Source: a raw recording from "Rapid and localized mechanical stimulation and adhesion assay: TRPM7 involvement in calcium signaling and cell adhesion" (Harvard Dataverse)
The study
The authors vibrate the gel beside cultured human umbilical vein endothelial cells (HUVECs) with a glass probe and record intracellular calcium. One series varies the gel coating to alter adhesion; another compares TRPM7 siRNA with non-targeting siRNA.

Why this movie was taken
It is one of many single-field recordings in the coating series, not chosen for what it shows. The label FN is read as the paper's Low Fn condition: 20 kPa polyacrylamide with 5% of the normal fibronectin and no crosslinker; no siRNA (from the file name). Left: DIC. Right: same field, YPet/ECFP ratio of the Cameleon sensor, higher meaning more calcium; log scale, blue <=1.5, cyan 2.0, green 2.7, yellow 3.7, red >=5. Brightness follows sensor fluorescence; colour in dim areas is unreliable. 40x widefield, 37 C; pixel size about 0.4 µm, inferred. Twelve unevenly spaced frames: 0, 30, 60, 90, 120, 197, 202, 212, 222, 232, 262, 292 s. The stimulus falls in the gap between frames 5 and 6: per the paper, the probe was set 6 µm from the cell edge, vibrated briefly (about 207 Hz) and lifted. The vibration is not filmed and the probe's position is not logged. Fluorescence was smoothed and background-subtracted; no bleach or drift correction.

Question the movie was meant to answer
Does the calcium ratio in the cell differ before and after the vibration, and if so where, by how much and for how long?

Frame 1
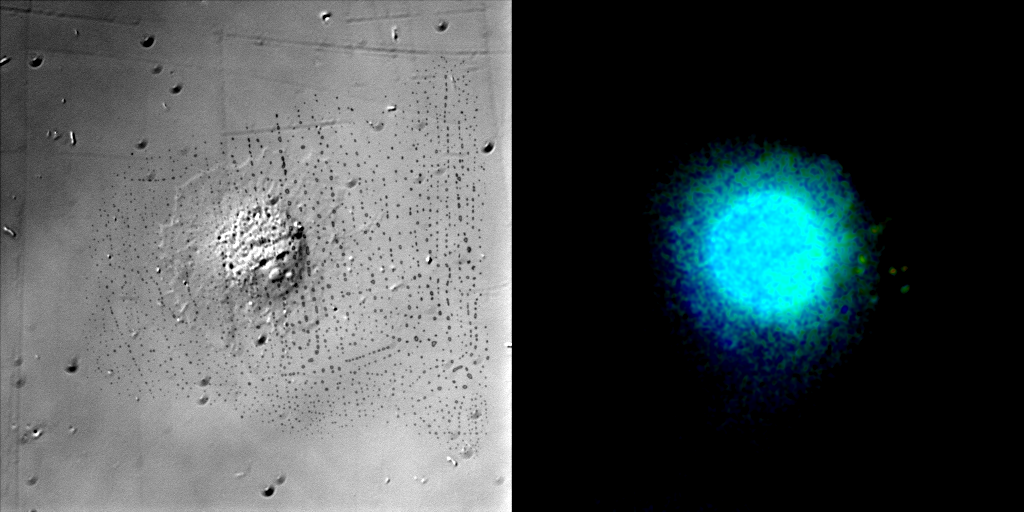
This endothelial cell keeps its cytosolic calcium low by pumping it out across the plasma membrane and into the ER, so that a brief opening of channels can act as a signal. In the vessel wall, such signals help endothelium respond to mechanical force, for example by adjusting nitric oxide production and contractility. Its Cameleon sensor reports this: calcium-bound calmodulin folds onto its target peptide, bringing ECFP and YPet closer and raising the ratio.

The cell holds the gel through integrins bound to fibronectin, linked inside to actin. Vibrating the gel should pull on these adhesions and could open stretch-sensitive channels; TRPM7 is the candidate the study tests. With only 5% of the normal fibronectin, less force may reach the cell, so a weak or absent response is plausible.

For now the cell is unstimulated and apparently alone, attached with a thick, granular, vacuole-rich centre and a thin, faintly outlined skirt. The cell body sits near a ratio of 2, consistent with resting calcium, though without calibration it gives no concentration. The body's slightly higher ratio on one side is too small to call a calcium gradient, and the thin periphery holds too little sensor to judge. The vacuoles might indicate stress, but one frame cannot show that.

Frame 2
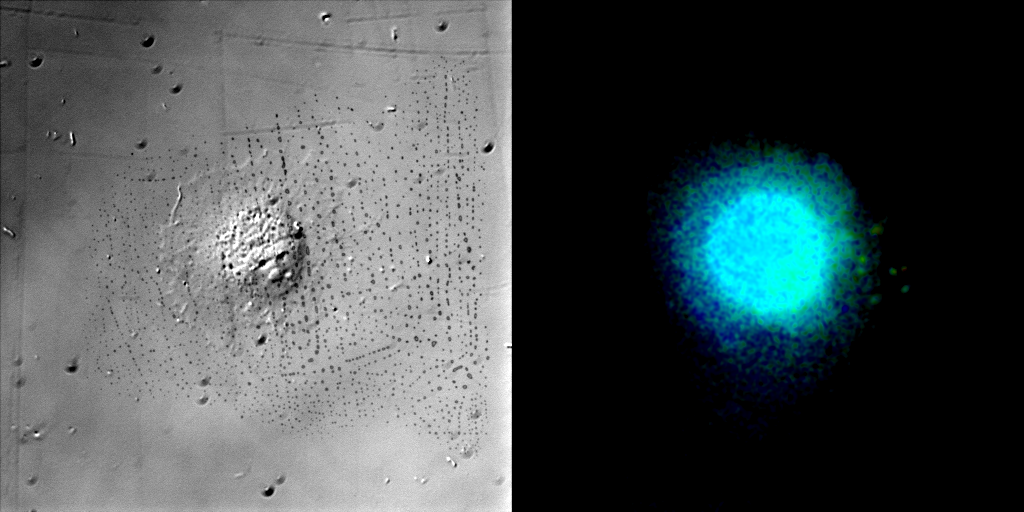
The cell is holding its resting calcium steady. The sensor ratio in the cell body stays near 2, so pumping still appears to balance leak, with no spontaneous rise visible in these two frames. The slightly higher ratio on the side with the larger vacuoles persists in the same place. That makes random noise less likely, but a fixed difference could come from cell thickness or misaligned sensor channels as easily as from calcium.

The cell is nevertheless active mechanically. A curved ridge now stands out along one margin of the thin skirt, where only faint traces were visible before. This is probably a membrane ruffle, formed when actin polymerises under a poorly anchored edge and lifts it; sparse fibronectin could favour that, though a drifting strand of debris is not excluded. The vacuoles in the cell body have also shifted relative to one another, consistent with ongoing organelle movement. Neither change comes with a visible calcium change in the body.

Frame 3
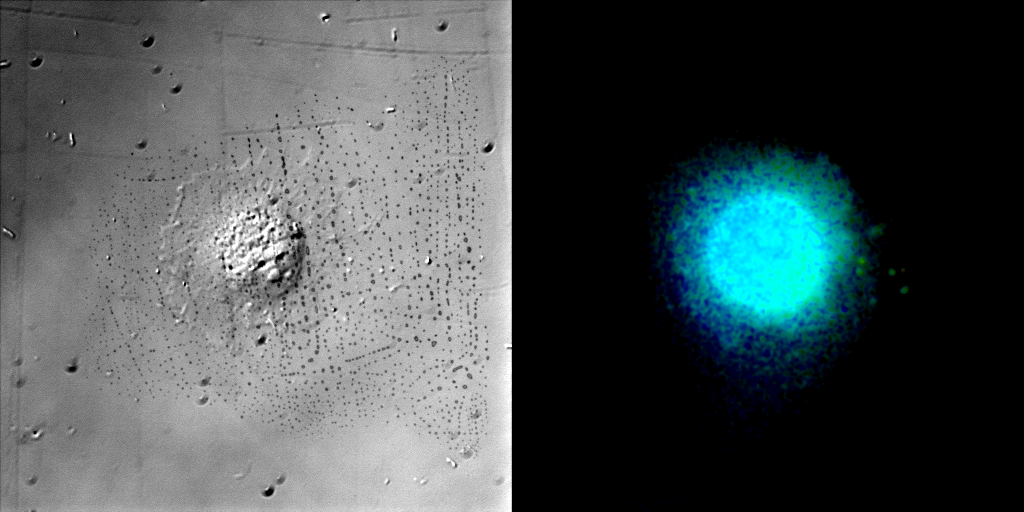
The cell is still at rest for calcium while its edge and interior keep remodelling. The body's ratio stays near 2 and the same side remains marginally higher. The contrast across the body looks slightly softer, but no more than frame-to-frame flicker, so influx and extrusion still appear balanced before the stimulus.

The raised ridge on the skirt's margin has lost its smooth, continuous profile, leaving a fainter, beaded outline along the same edge. That favours a membrane ruffle over drifting debris: actin probably lifted the edge briefly, then the fold collapsed or broke into smaller folds as the network disassembled, though a focus change could contribute. With few fibronectin sites to hold it, such an edge might fail to form lasting adhesions, but the adhesions themselves are not visible here.

The vacuoles have rearranged again within about 30 s, consistent with active cytoplasm. None of this remodelling comes with a detectable calcium rise in the body.

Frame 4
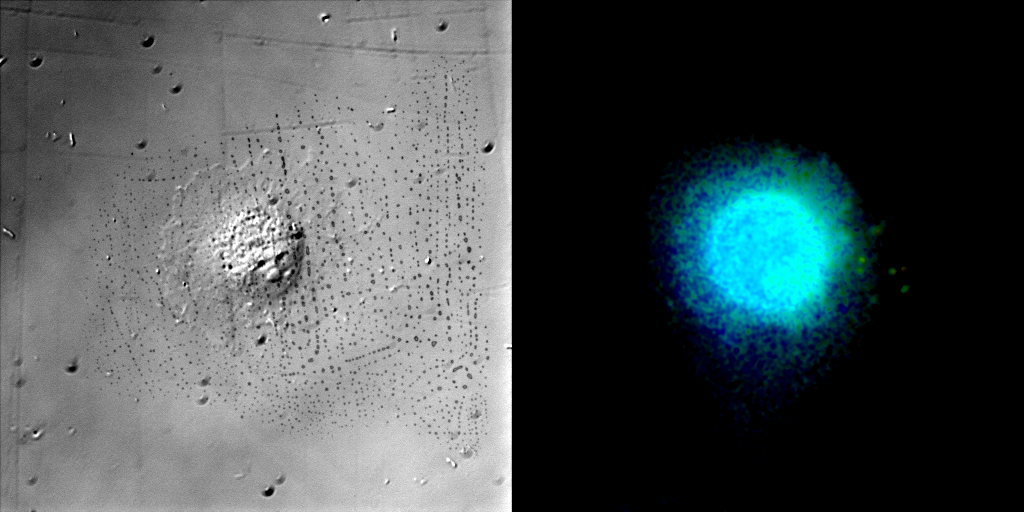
The cell is still holding its resting calcium, so extrusion continues to match leak. The ratio in its body remains near 2, with no spike or spreading wave. The marginally higher side, over the larger vacuoles, looks a little more compact, but the difference is within the flicker of earlier frames. A patch that stays in place this long is unlikely to be a calcium puff, which in other cells fades within about a second. Local thickness, cell movement between the two emission images or vacuoles displacing the cytosolic sensor are likelier explanations, though a small steady calcium difference is not excluded.

The vacuoles have shuffled again and the skirt's margin remains broken into short folds, without clear advance or retreat. Probably actin keeps turning over there while the cell's footprint stays put. This continuing movement, without a detectable calcium rise, suggests that ordinary remodelling does not trigger a cell-wide signal here, which is a useful baseline for the vibration.

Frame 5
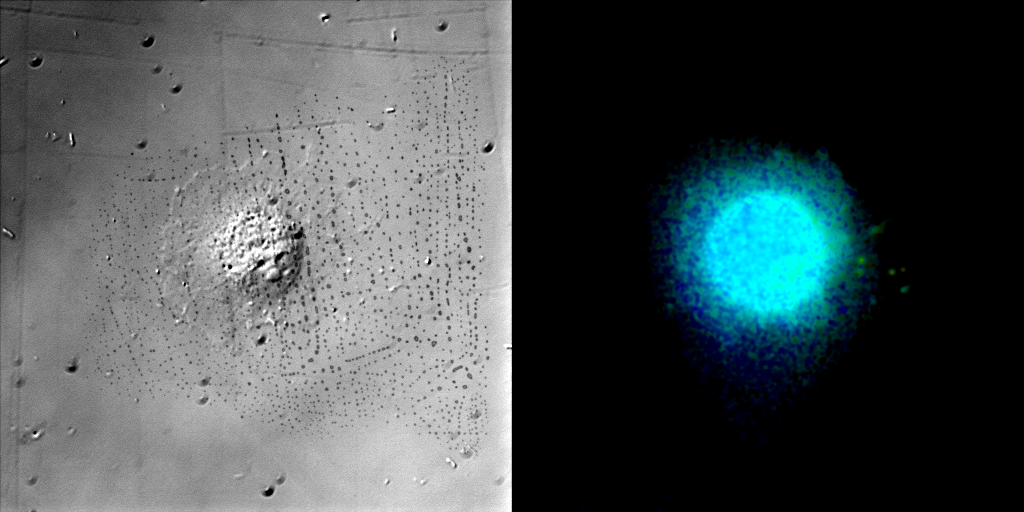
The cell reaches the last view before the stimulus with its calcium still at rest. The body's ratio remains near 2 and the same side is still marginally higher, so leak and extrusion have looked balanced in all five baseline samples. Sampling about every 30 s could miss a brief local puff. Cell-wide calcium spikes in other endothelial cells often last tens of seconds, so repeated large oscillations would probably have shown up at least once. A clear, sustained rise in the body after the vibration would therefore be hard to dismiss as spontaneous activity.

The vacuoles have shifted slightly again, while the skirt's folded margin has hardly moved. Organelle movement evidently continues, but the cell is neither spreading nor retracting visibly, so its adhesions are probably holding on the sparse fibronectin. The slight ratio differences in the skirt stay within the noise of thin, sensor-poor cytoplasm and do not indicate a calcium signal at the edge.

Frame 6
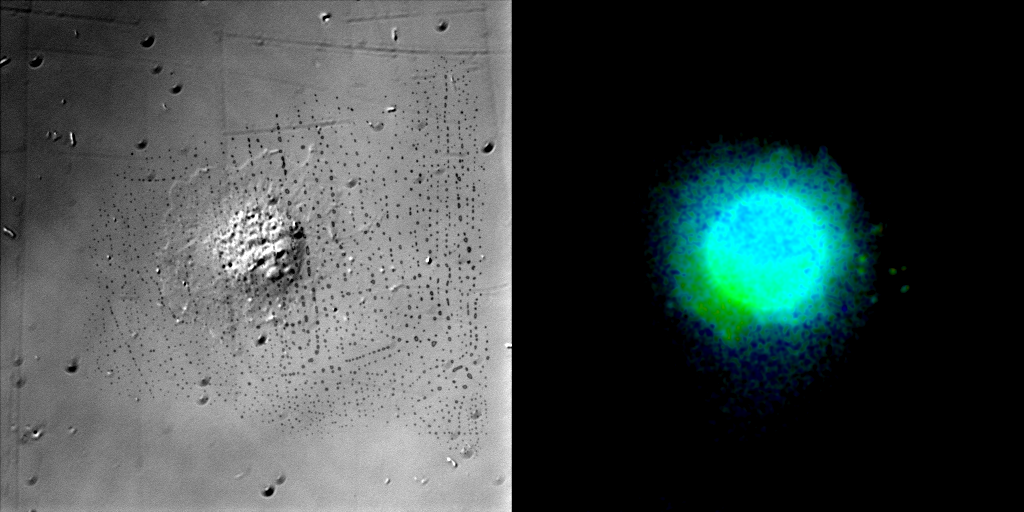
The cell now has a localised calcium rise, in the first view after the vibration. Cytoplasm beside one flank of the body has gone from a ratio near 1.9 to about 2.5, reaching 2.7 at its centre. The adjoining body edge has risen from about 2.0 to 2.3, and the rise grades into roughly a quarter of the body. The opposite half stays at 2.0, so this isn't a cell-wide spike.

Calcium probably entered through stretch-opened channels, perhaps TRPM7, where the gel pulled hardest, while buffers, pumps and mitochondria limited its spread. ER release could contribute, or this may be the remnant of a wider, unseen rise. Without the probe's position, the patch cannot be tied to the stimulated side. Sensor brightness there barely changed and the opposite edge shows no matching drop, so thickened cytoplasm or misaligned sensor channels fit poorly.

Part of the ruffled margin, well round the cell from the rise, carries smoother folds. The body's vacuoles have rearranged and moved about 0.5 µm obliquely away from the side of the rise, while the thin margin holds. By the recording's schedule this interval is 120 to 197 s, longer than the labels suggest, leaving onset and peak unknown.

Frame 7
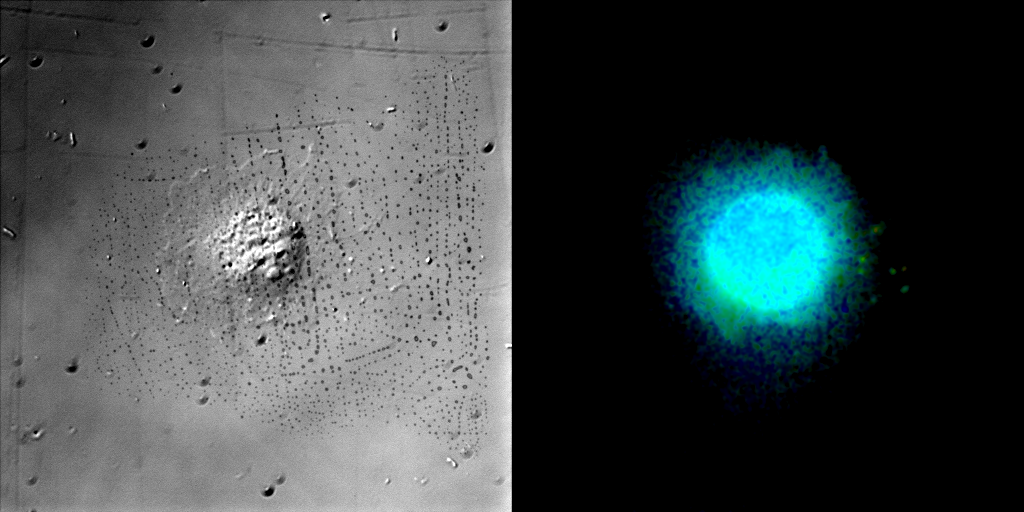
The cell is clearing its local calcium rise. The flank cytoplasm has fallen from a ratio of about 2.5 to 2.1, and the adjoining body edge from 2.3 to 2.1, so each has lost nearly two-thirds of its excess but remains raised, the body edge as a broad crescent. By the recording's schedule this took only about 5 s (197 to 202 s), so influx or release had probably largely stopped, letting plasma membrane and ER pumps, mitochondria and diffusion into the larger body win. Sensor unbinding may slow the apparent decline.

The rest of the body stayed near 2 as the patch faded, so the signal did not regenerate as a wave; probably too little calcium arrived to recruit ER release through IP3 receptors. The cell's vacuoles, outline and ruffles are almost unchanged over these seconds, so a fixed difference in thickness cannot explain so quick a fade, though brief movement between the two emission exposures is not excluded. Whether the vibration caused the rise remains unproven.

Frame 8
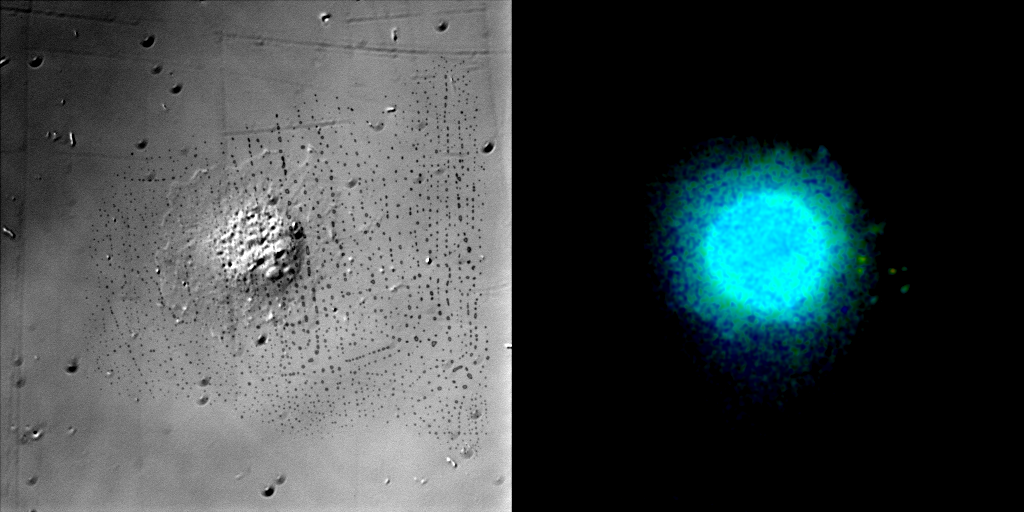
The cell has cleared about four-fifths of its calcium rise, so pumping and uptake are still winning and no large sustained influx is evident. By the schedule, 10 s have passed (202 to 212 s): the flank cytoplasm has fallen to a ratio of about 2.0, still a little above its resting 1.9, and the crescent of body edge beside it is also near 2.0, close to the rest of the body. The decline is slowing, with most of the loss having come in the first 5 s.

The body edge and flank have fallen in step, which favours one calcium transient shared between them, probably graded from the flank into the larger body, over a purely local artefact. A fade mostly complete within 15 s of first view fits plasma membrane and ER pumps emptying the cytosol, though mitochondrial uptake and diffusion cannot be separated from them. The slight excess over the larger vacuoles resembles the cell's baseline asymmetry. The vacuoles have moved again, but the thin margin hasn't retracted.

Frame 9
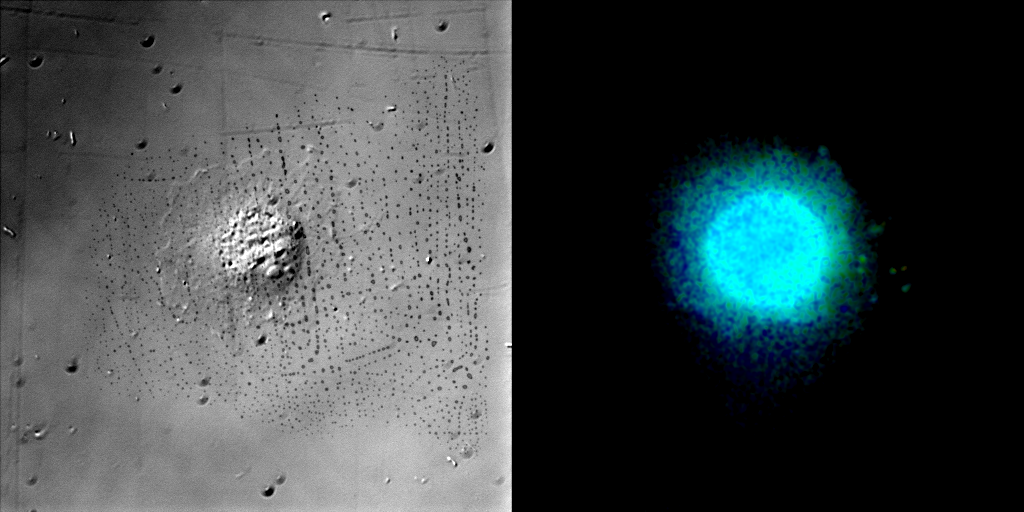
The cell's calcium is still settling on the side of the rise while the body is back at rest. By the schedule another 10 s have passed (212 to 222 s), and the flank cytoplasm has fallen again, to a ratio of about 1.93 against its resting 1.86, leaving roughly a tenth of the excess. The body stays near 2, so leak and extrusion are close to balance. A slow tail like this could be calcium returning from mitochondria, slight residual influx, or pumps working more slowly as calcium nears rest. No second release from the ER is supported.

A different flank, across the body from the rise and beside small sensor-bright specks, looks marginally higher (about 2.06 from 2.03). That is too small and too close to the specks to call a signal.

The body's granular contents now lie about 1 µm from their last position before the vibration, obliquely away from the side of the rise, and the sensor-rich cytoplasm on and next to that side has drawn in by about 2 µm. The gel and the thin margin have not moved. Calcium-activated myosin could pull this way, but so could ordinary slow movement of the cell body.

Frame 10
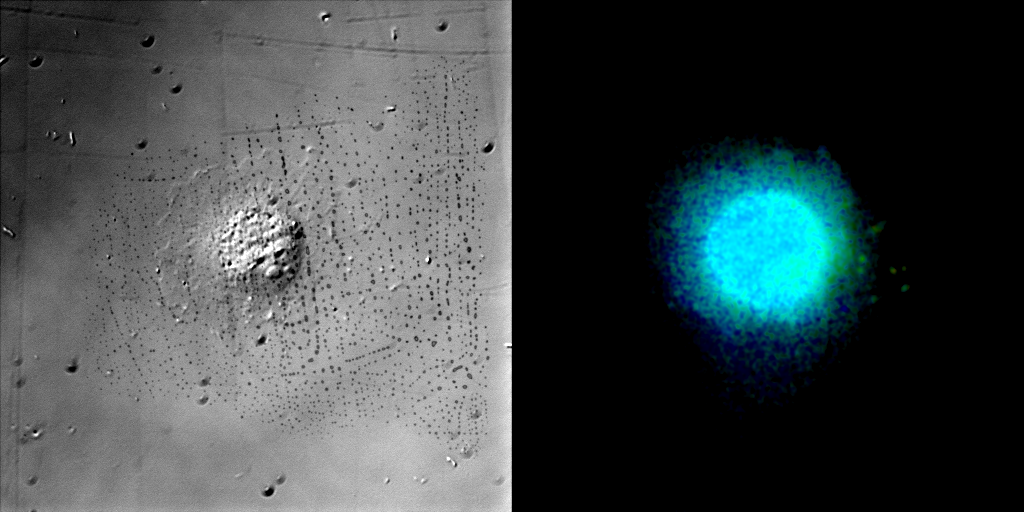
The cell is holding its body calcium near baseline. By the schedule another 10 s have passed (222 to 232 s), and the ratio there stays close to 2. Cytoplasm on the flank of the rise is steady at about 1.92, within a tenth of the original excess above rest, so leak and extrusion look nearly balanced about 35 s after the rise was first seen.

The thin cytoplasm on the flank across the body has edged up again, from about 2.06 to 2.11, above its baseline of 2.03 and beyond the flicker seen there before the vibration. The first rise did not spread here, because the cytoplasm between the two sites shows no matching increase. A small separate influx kept local by pumps and buffers could do this. However, it lies beside small sensor-bright specks, whose own ratio fluctuates and also went up, so a shift in background or sensor-channel alignment explains it at least as well. I would not call it a second transient.

The vacuoles keep rearranging, but the body has not moved further in these 10 s and the thin margin holds.

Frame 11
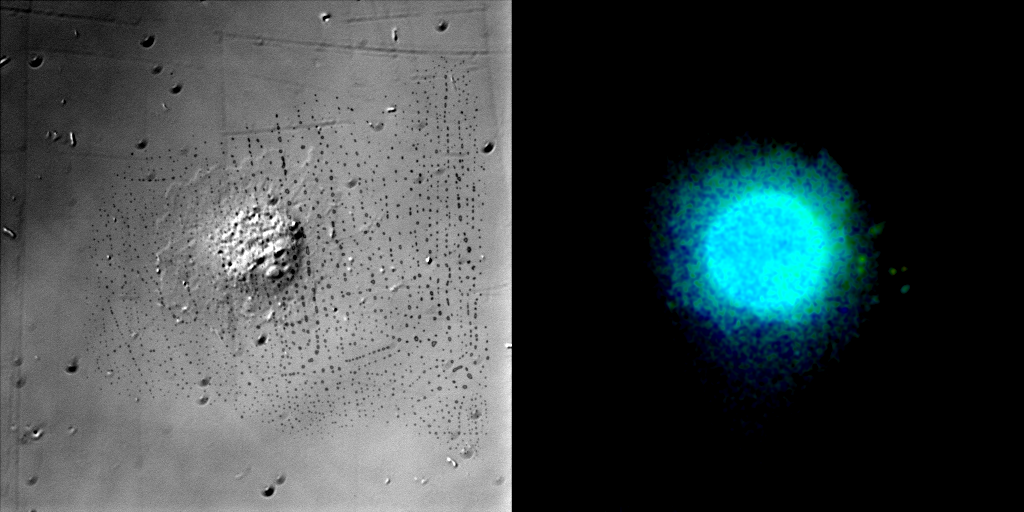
The cell remains at resting calcium, with leak and extrusion still apparently balanced about 65 s after the rise was first seen. By the schedule, 30 s have passed (232 to 262 s). The body's ratio stays close to 2, with its familiar slight excess on the same side, so neither slow refilling of the ER nor a sustained influx has visibly lifted cytosolic calcium. The flank of the original rise is at about 1.91, only a trace above where it began and close to the limit of baseline flicker.

The flank across the body has lost most of its slight elevation, from about 2.11 to 2.05, without any change across the body. That weakens the case for a persistent leak through channels there. A tiny local influx that has now ended is possible, but the neighbouring bright specks and noise in this dim region explain it equally well.

The vacuoles have rearranged again and the margin's folds have changed subtly, probably through ongoing transport and actin turnover. The body has stayed displaced without moving further away, and the thin margin still holds, so the brief signal has not been followed by detachment.

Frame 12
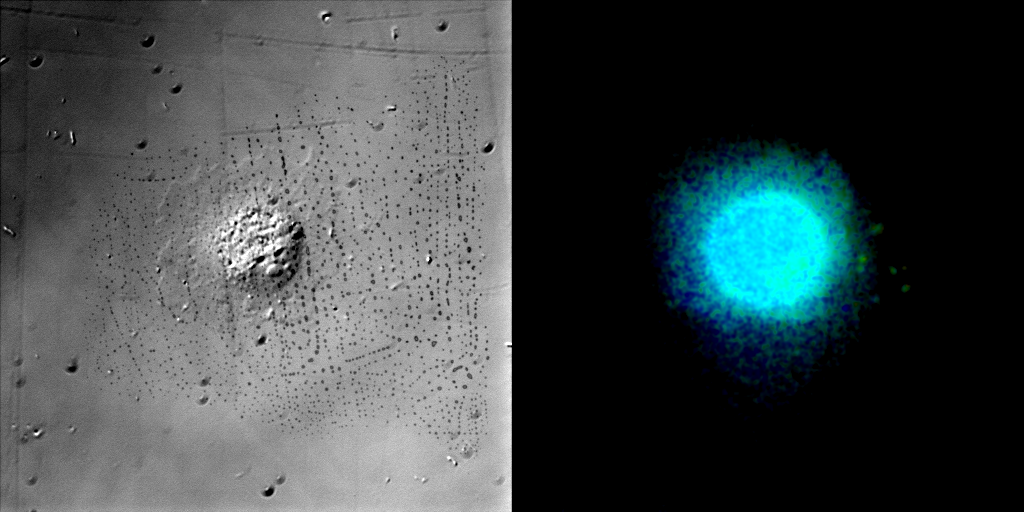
The cell ends the recording at resting calcium, about 95 s after the rise was first seen (by the schedule, 262 to 292 s). The body's ratio stays near 2, with the same slight excess on its usual side. Both flanks are within their earlier flicker, so extrusion balances leak and no oscillation or clear second transient appears in these samples.

Taken together, the calcium ratio differed briefly after the vibration. It rose from about 1.9 to 2.5 in the flank cytoplasm and from 2.0 to 2.3 at the adjoining body edge, lost about four-fifths of that within 15 s of first view, and then tailed off. Brief influx through stretch-opened channels, cleared before it could recruit much ER release, is probably the simplest account. However, the true peak may have been missed, and neither TRPM7 nor the sparse fibronectin's effect can be judged from one cell.

The body made its largest move between views 30 s apart, about 1 µm further obliquely away from the side of the rise, with its vacuoles rearranging most. Since calcium was already low, any link would have to outlast the signal, for example through myosin. The thin margin and gel held still, so the cell did not detach.

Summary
This endothelial cell keeps cytosolic calcium low by pumping it out and into the ER. Force reaching it through fibronectin-bound integrins can probably open calcium channels. Times follow the recording schedule.

From 0 to 120 s the Cameleon ratio in the body stayed near 2, slightly higher on one side, so leak and extrusion looked balanced. Vacuoles shuffled and the skirt's margin folded and flattened, probably through actin turnover, without a detectable calcium rise.

At 197 s, the first view after vibration, cytoplasm on one flank stood at about 2.5 (2.7 at its centre) and the adjoining body edge at 2.3, grading into about a quarter of the body. Flank and edge fell in step, losing nearly two-thirds of the excess by 202 s and about four-fifths by 212 s, with a small tail in the flank afterwards. Pumps, mitochondrial uptake and diffusion probably cleared the calcium together. No clear second rise or detachment followed, and the signal did not become a cell-wide wave. The body's contents did slide 1–2 µm obliquely away from the side of the rise by 292 s, while the thin margin and gel stayed put.

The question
Yes, for this cell, with limits. The ratio differs briefly after vibration: one flank went from 1.9 to about 2.5 and the adjoining body edge from 2.0 to 2.3 at 197 s, while the opposite half of the body did not change. The body edge, where sensor is plentiful, is the firmer evidence. About a fifth of the excess was left at 212 s and a tenth at 222 s (labelled 212 s), and by 292 s it was within baseline flicker. Onset and peak fall in the 120–197 s gap, so the size is a minimum and the true duration unknown. Two other cells on the same coating differ widely, one with a wider, longer rise and one with no clear response. A fully coated cell gave a stronger localised rise, and a cell on uncoated gel a weak, diffuse one. Without probe position or an unvibrated control, cause and stimulated side remain unproven.

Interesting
The rise stayed on one side and did not regenerate. This could mean local influx too small to recruit IP3 receptors, or the tail of a wider transient. I am confident of the locality in the frames recorded, unsure of the cause. Faster imaging through the vibration, with calcium-free medium or IP3-receptor block, would separate them.

The cell body moved away obliquely after the rise, by about 0.5 µm at 197 s, 1 µm at 222 s and up to 2 µm at 292 s on its trailing side. Sensor-rich cytoplasm on and next to the side of the rise drew in by 2–3 µm. Calcium-activated myosin might pull it, but the body was already creeping in another direction before vibration, and two other cells' bodies also shifted, one of them on uncoated gel. My confidence in the movement is high and in the link low. Sham-treated cells and a myosin inhibitor would test it.

A flank across the body from the rise edged up from 2.03 to 2.11 at 232 s and fell back by 292 s. It could be a small separate influx, but it lies beside sensor-bright specks with fluctuating ratios. My confidence is very low. Confocal ratio imaging with a calcium-insensitive control sensor would decide.

